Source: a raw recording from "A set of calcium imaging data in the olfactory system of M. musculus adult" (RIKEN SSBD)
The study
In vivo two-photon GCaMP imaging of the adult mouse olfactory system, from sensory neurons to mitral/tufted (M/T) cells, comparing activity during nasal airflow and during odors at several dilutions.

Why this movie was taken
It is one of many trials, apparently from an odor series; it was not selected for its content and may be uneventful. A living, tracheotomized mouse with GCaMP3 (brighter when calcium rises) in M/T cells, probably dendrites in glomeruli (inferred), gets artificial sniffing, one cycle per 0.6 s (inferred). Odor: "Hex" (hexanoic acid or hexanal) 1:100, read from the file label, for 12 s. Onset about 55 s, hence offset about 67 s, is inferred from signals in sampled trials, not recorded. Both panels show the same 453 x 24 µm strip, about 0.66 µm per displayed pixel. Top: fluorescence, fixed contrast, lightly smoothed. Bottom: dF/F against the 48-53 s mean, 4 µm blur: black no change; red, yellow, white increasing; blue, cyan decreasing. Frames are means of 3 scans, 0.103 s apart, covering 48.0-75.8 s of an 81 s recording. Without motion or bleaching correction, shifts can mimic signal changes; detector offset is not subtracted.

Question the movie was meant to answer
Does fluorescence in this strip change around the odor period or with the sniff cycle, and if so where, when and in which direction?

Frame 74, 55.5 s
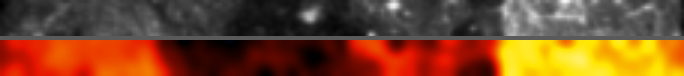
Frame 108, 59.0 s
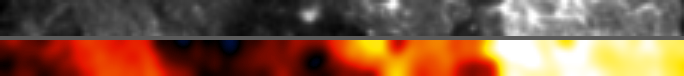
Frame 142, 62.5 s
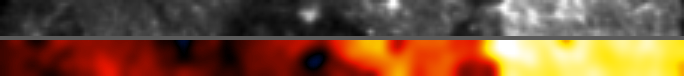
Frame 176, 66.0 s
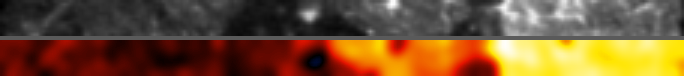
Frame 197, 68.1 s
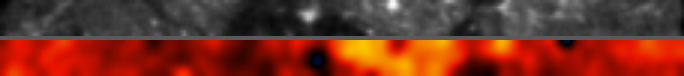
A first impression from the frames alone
Odor moves two glomerular regions from nearly in step to nearly opposite sniff phase. In plain air both ends crest within a few hundredths of a second. During odor, once the textured neuropil is back on scale, it crests about 0.25-0.3 s away from the core in a 0.6 s cycle. A fixed focus wobble should keep its relative timing. Inference: different receptor latency, slow calcium summation in the strongly driven tufts, or inhibition on each sniff. Two caveats: at half a cycle, lag and lead cannot be told apart, and without a sniff record it is unknown which end moved. On the first odor sniff the textured neuropil was only about 0.1 s later, so the offset may grow over sniffs.

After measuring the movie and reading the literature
Odor reverses one brain patch's sniff rhythm
In one imaged field of one mouse's smell-processing brain area, a strongly odor-driven patch that normally brightens together with its neighbors on every artificial sniff slips later during the odor until it brightens about half a cycle late, and it stays reversed for about 7 seconds after the inferred end of the odor, in 4 of 4 repeat trials.

No sniff pressure, valve record, blank trial or second odor came with these films, so cause and odor specificity are untested. What follows is four trials of one field in one mouse, as far as the record says.

Every 0.6 s artificial sniff brightens several patches of mitral/tufted dendrites in this strip, even in plain air. Before odor the left neuropil, the core and the textured right-hand patch crest within about 30 ms of each other in 4 of 4 trials. Late in the odor the textured patch crests 290-308 ms from the left neuropil and 197-248 ms from the core, again in 4 of 4. The first reader's observation is therefore right, with the larger figure belonging to the left neuropil.

It is mainly the textured patch that moves: 205-228 ms later on a fixed clock, against 57-72 ms earlier for the left neuropil. The shift grows from roughly 30-100 ms in the first two seconds, which favors a lag. Individual crests are noisier: the second odor sniff is less delayed than the first in all four trials. The effect is also not confined to this patch, because dim tissue between left and core shifts weakly in 4 of 4.

Noise gives at most 22 ms (main). Averaging three scans delays all regions equally, and the subregion without clipping agrees. All textured pixels share the phase late in odor in 4 of 4. Motion is unlikely, since trial 9 barely drifts and shows the same shift, but depth was not recorded and landmark brightness wanders slightly.

After odor the rhythm stays inverted to the end of all four films. In trials 7 and 8 mean fluorescence and sniff amplitude are back at their starting values while timing is still moved by 270-290 ms, which a loaded indicator cannot explain. In trials 9 and 10 the rhythm is weak and fluorescence is below baseline, so that argument rests on 2 of 4. Lingering odor is the serious rival.

Mechanism is inference: altered or adapting sensory drive, sniff-locked inhibition, or both.

The basic effect is probably known. By its title and recalled abstract, Iwata et al. 2017, the likely source, reports odor-evoked phase shifts; it could not be opened. The nearest paper opened shows mitral cells firing about 60 ms earlier during odor, and another shows inverted glomerular population responses lasting seconds after odor. What may be left as new is the slip over many sniffs and the inverted phase after odor. It deserves raw data with recorded sniffs, measured odor clearance and a blank.

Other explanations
1. Residual odor in tubing or mucus explains the persistence. For: onset and offset are only inferred, and the signal falls over seconds after 67 s. Against: mean fluorescence is at or below baseline late in 4 of 4; a weak dose could still set phase. About 45%, after-odor part only.

2. Sniff-locked inhibition from neighbors. For: late fluorescence 14-19% below baseline in trials 9 and 10; weak shifts in nearby dim tissue. Against: trials 7 and 8 are not below baseline; no block or interneuron record. About 30% as main cause.

3. Receptor adaptation or slow odor clearance delaying OSN firing. For: slip grows as the tonic response falls from about 4.1 to 2.7 F/F0. No OSN movie available. About 40% (can coexist with 2).

4. Calcium summation or saturation: below 5% (above).

5. Motion or focus. For: drift of about 0.7-0.95 µm in x at two of three landmarks in three trials; landmark wobble up to 0.21 µm in x during odor at spot 393, which lies inside the responding core; landmark brightness phases wander at 0.2-2.4% amplitude outside that core; no z record. Against: trial 9, with almost no drift, shows the same shift; phase is graded and uniform over the patch. About 4%.

6. Clipping, 3-scan averaging or projection. The frames average three scans equally for all regions, 5.8 samples per sniff, so averaging cannot create a relative delay; Nyquist is about 4.9 Hz, so waveform detail is lost and faster pulsation could alias, but not as a repeatable sniff-locked shift in 4 of 4 trials. Unclipped B agrees with A. The excerpt stops at 75.8 of 81 s, so recovery is unseen. Below 2%.

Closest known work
Nearest opened: PMC7378796 (section read). In anesthetized mice putative mitral cells fire earlier during odor (269 to 207 ms after inhalation, 21 cell-odor pairs), putative tufted cells hold timing with an early hyperpolarization. Same: odor changes sniff timing. Differs: an advance of about 60 ms in single cells, not a lag of 205-228 ms in a glomerular patch.

PMC13066794 (passages opened): mouse M/T glomerular population responses after odor are inverted and persist for seconds. Same: long inverted afterimage. Differs: response amplitude across glomeruli in what was read, not sniff phase.

Probable source, Iwata et al. 2017 (no PMC id found, NOT opened): odor-evoked phase shifts of airflow-driven rhythms, by recalled abstract the same basic effect.

PMC12506969 (passages opened): cites Iwata for glomerulus-specific mechanosensory oscillation and phase coding.

PMC8059884 (passages opened): glutamate drive to M/T dendrites facilitates, adapts or is suppressed over successive inhalations. PMC8578712 (passages opened): blockers hardly change inhalation-linked drive dynamics, favoring an OSN origin. PMC6597857 (one passage opened): possible feedforward inhibition behind longer-latency responses.

Patterson et al. 2013, odor afterimage: only seen cited, not opened.

Left as possibly new: the slip over about 10 sniffs and the inverted sniff phase after odor.

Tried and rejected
Clipping; kinetics by deconvolution (a weak test); detrending and noise; repeated frames; one fixed-phase added component. Motion checked by landmarks and phase maps: made unlikely, not excluded in z. Withdrawn on re-check: that landmarks show no phase change (their weak brightness rhythm does wander), that crests rise smoothly from the first sniff (the second is low in 4 of 4), and that only the textured patch shifts (dim tissue shifts weakly in 4 of 4). In the post-odor pixel test only 37-45% of textured pixels are significant in trials 9 and 10, against 95-96% in 7 and 8. The core's post-odor phase is too weak to use. Ten searches found no open copy of the source paper.

